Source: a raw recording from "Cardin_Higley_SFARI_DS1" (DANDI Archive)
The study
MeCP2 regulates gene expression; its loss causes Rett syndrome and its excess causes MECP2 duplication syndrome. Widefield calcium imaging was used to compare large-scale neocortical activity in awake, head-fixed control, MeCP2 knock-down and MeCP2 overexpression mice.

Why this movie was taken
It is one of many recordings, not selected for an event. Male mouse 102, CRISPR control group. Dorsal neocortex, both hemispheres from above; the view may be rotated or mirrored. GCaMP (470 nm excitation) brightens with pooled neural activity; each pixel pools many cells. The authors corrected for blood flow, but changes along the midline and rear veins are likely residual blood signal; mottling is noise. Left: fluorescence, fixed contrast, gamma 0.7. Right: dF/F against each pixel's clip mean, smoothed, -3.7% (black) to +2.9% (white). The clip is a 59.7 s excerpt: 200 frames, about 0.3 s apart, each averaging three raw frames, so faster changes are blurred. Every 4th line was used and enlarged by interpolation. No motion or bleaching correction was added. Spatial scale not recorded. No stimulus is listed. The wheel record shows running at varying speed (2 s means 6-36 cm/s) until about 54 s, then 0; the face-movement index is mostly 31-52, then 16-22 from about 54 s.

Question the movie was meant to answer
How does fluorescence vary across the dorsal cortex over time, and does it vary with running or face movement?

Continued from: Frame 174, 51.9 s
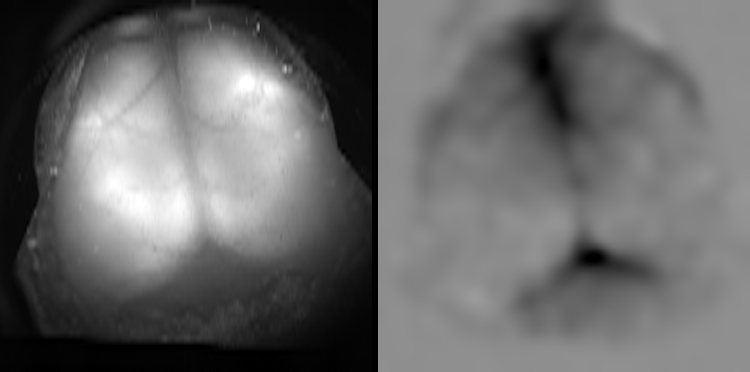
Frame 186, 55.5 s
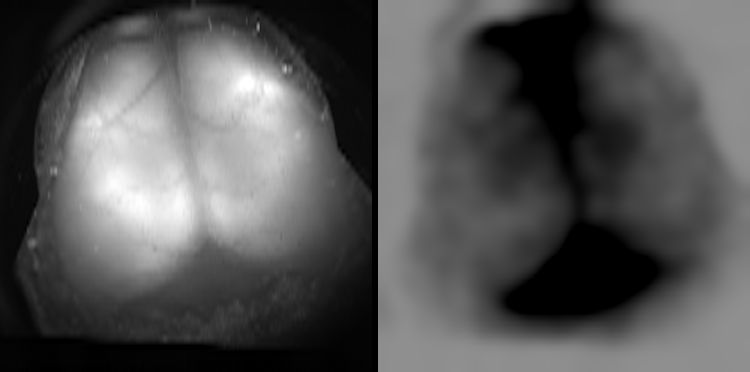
The cortex has one last bilateral activation, then sinks into a sustained low state as running slows and stops and face movement drops near 54 s, the first cortical change here to coincide with a lasting behavioural switch. At 52.5 s posterior and lateral areas rise, and at 53.1 s both hemispheres stay raised although the venous junction has darkened again, favouring shared excitation. By 53.7 s one hemisphere has fallen below average while the other holds laterally; both then decline, most steeply from 54.9 to 55.5 s.

Paired patches beside the midline fall below their surroundings from 53.7 s and are about 1% lower than them by 55.5 s. They are probably limb sensorimotor cortex losing locomotor input: during running, touch-driven activity rises in the limb representation (PMC7556878), and matching patches darken when other control recordings come to rest. Waning arousal could lower the rest.

The junction saturates dark by 53.7 s and, unlike earlier swings, stays so; the anterior midline, already dark as the mouse slowed, saturates by 55.5 s. In other work dural vessels and veins draining to the sinus shrink or lose blood during locomotion (PMC4181491, PMC11931294), so refilling at rest probably contributes and deepens the broad fall. Separate patches are harder to explain that way.

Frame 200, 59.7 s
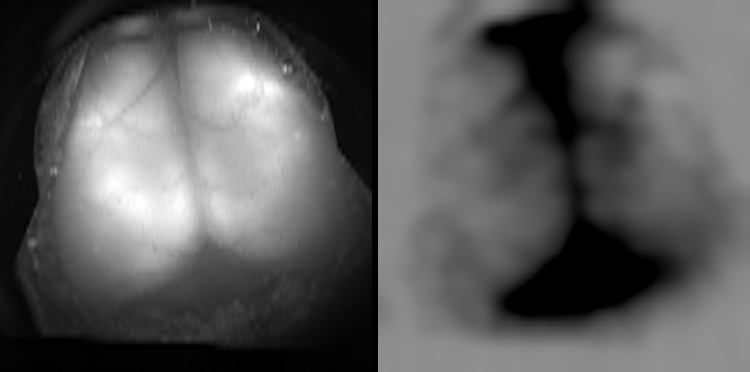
The cortex stays mostly below its clip average while the mouse sits still, but it keeps fluctuating, so rest lowers its level without silencing it. After a slight recovery at 56.1 s, both hemispheres reach their deepest low at 57.0 s, frontal and medial areas most. Posterior and lateral cortex leads the rebound from 57.3 s, and by 58.5 s lateral cortex is back at its mean. Medial cortex then falls again by 59.1 s, while at 59.4 s anterolateral cortex in one hemisphere brightens above average before fading toward it by 59.7 s, probably a local activation. Such swings without running probably reflect the slow, spontaneous synchrony known from quiet wakefulness.

The paired patches follow these swings but remain roughly 0.7 to 1.3% below their surroundings throughout, even at 58.2 s when they look faint. Their deficit is therefore lasting, as lost locomotor input would predict, with the wider fluctuation superimposed.

The venous junction stays saturated dark throughout, consistent with fuller veins or a settled brain position. The anterior midline narrows and widens with the cortex, so blood probably contributes. One stop alone cannot establish a behavioural link.

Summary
Neurons across both hemispheres rise and fall in shared activity, which GCaMP reports as calcium-dependent brightening pooled over many cells. While the mouse ran, the cortex did not hold one level. It surged at about 1.2 and 2.7 s, sank to a bilateral low at 17.1 s, recovered in front-first steps by 24.6 s, and then alternated between brief rises (27.0, 31.8, 49.2, 52.5-53.1 s) and falls (33.0, 41.1, 46.5 s). Regions sometimes separated: posterior, probably visual, cortex rose on both sides at 8.7-9.6 and 13.8-14.1 s; frontal cortex led at 6.3, 18.3 and 37.5 s; mid-lateral, possibly somatosensory, cortex led at 49.2 s. Shared cortical, thalamic or neuromodulatory drive probably produced these swings, with local input shaping the patches. After running stopped near 54 s, both hemispheres fell to their deepest low at 57.0 s, then fluctuated mostly below average. The midline sinus and venous junction often reversed within one frame and stayed dark after the stop. Surface vessels did not visibly shift, so blood volume, venous pressure or brain height overlies the neural signal more plausibly than sideways movement.

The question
Spatial variation over time is clear: bilateral rises (2.7, 49.2 s), bilateral lows (17.1, 57.0 s) and regional patterns (9.0, 14.1, 49.8 s). During running, mean cortical level does not follow wheel speed in 2 s averages (r about -0.1) and leans only weakly with face movement (r about 0.4). The veins do track speed (junction r about 0.7, anterior midline about 0.6), mostly because they darken as the mouse slows after 48 s. Running and face movement drop together near 54 s, and cortex averages about 1.5% below its mean afterwards. That fits lower activity at rest, but the two behaviours cannot be separated in one stop, and venous darkening could deepen the fall.

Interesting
1. Paired patches beside the midline dropped about 1% below their surroundings at the stop and stayed there to the end. They are probably limb sensorimotor cortex losing locomotor input. The same patches darken when this mouse rests in another recording, and in another control mouse they brighten with running and darken at the stop. Confidence is moderate to high for the link to running, moderate for the cause. Align many stops to limb-evoked maps.

2. A mid-posterior patch outlasted the cortex-wide fall in one hemisphere (49.8-50.1 s), as one did at 2.1 s and, against dark veins, at 33.0 and 39.6-39.9 s. This could be local sensory or recurrent activity. Confidence is moderate, since neither venous spillover nor a sideways shift readily explains it. Test with whisker tracking and two-photon imaging there.

3. The venous junction flipped sign within one frame (25.8-26.1, 50.7-51.0 s) and was dark at rest, as in this mouse's other recording, though a second control mouse did not show the same rest effect there. Dural vessels mostly constrict during running in other work (PMC4181491), and less blood should let more fluorescence through. Confidence is high that this is not mainly neural, low on mechanism. Test with the violet reference channel and GFP-only mice.

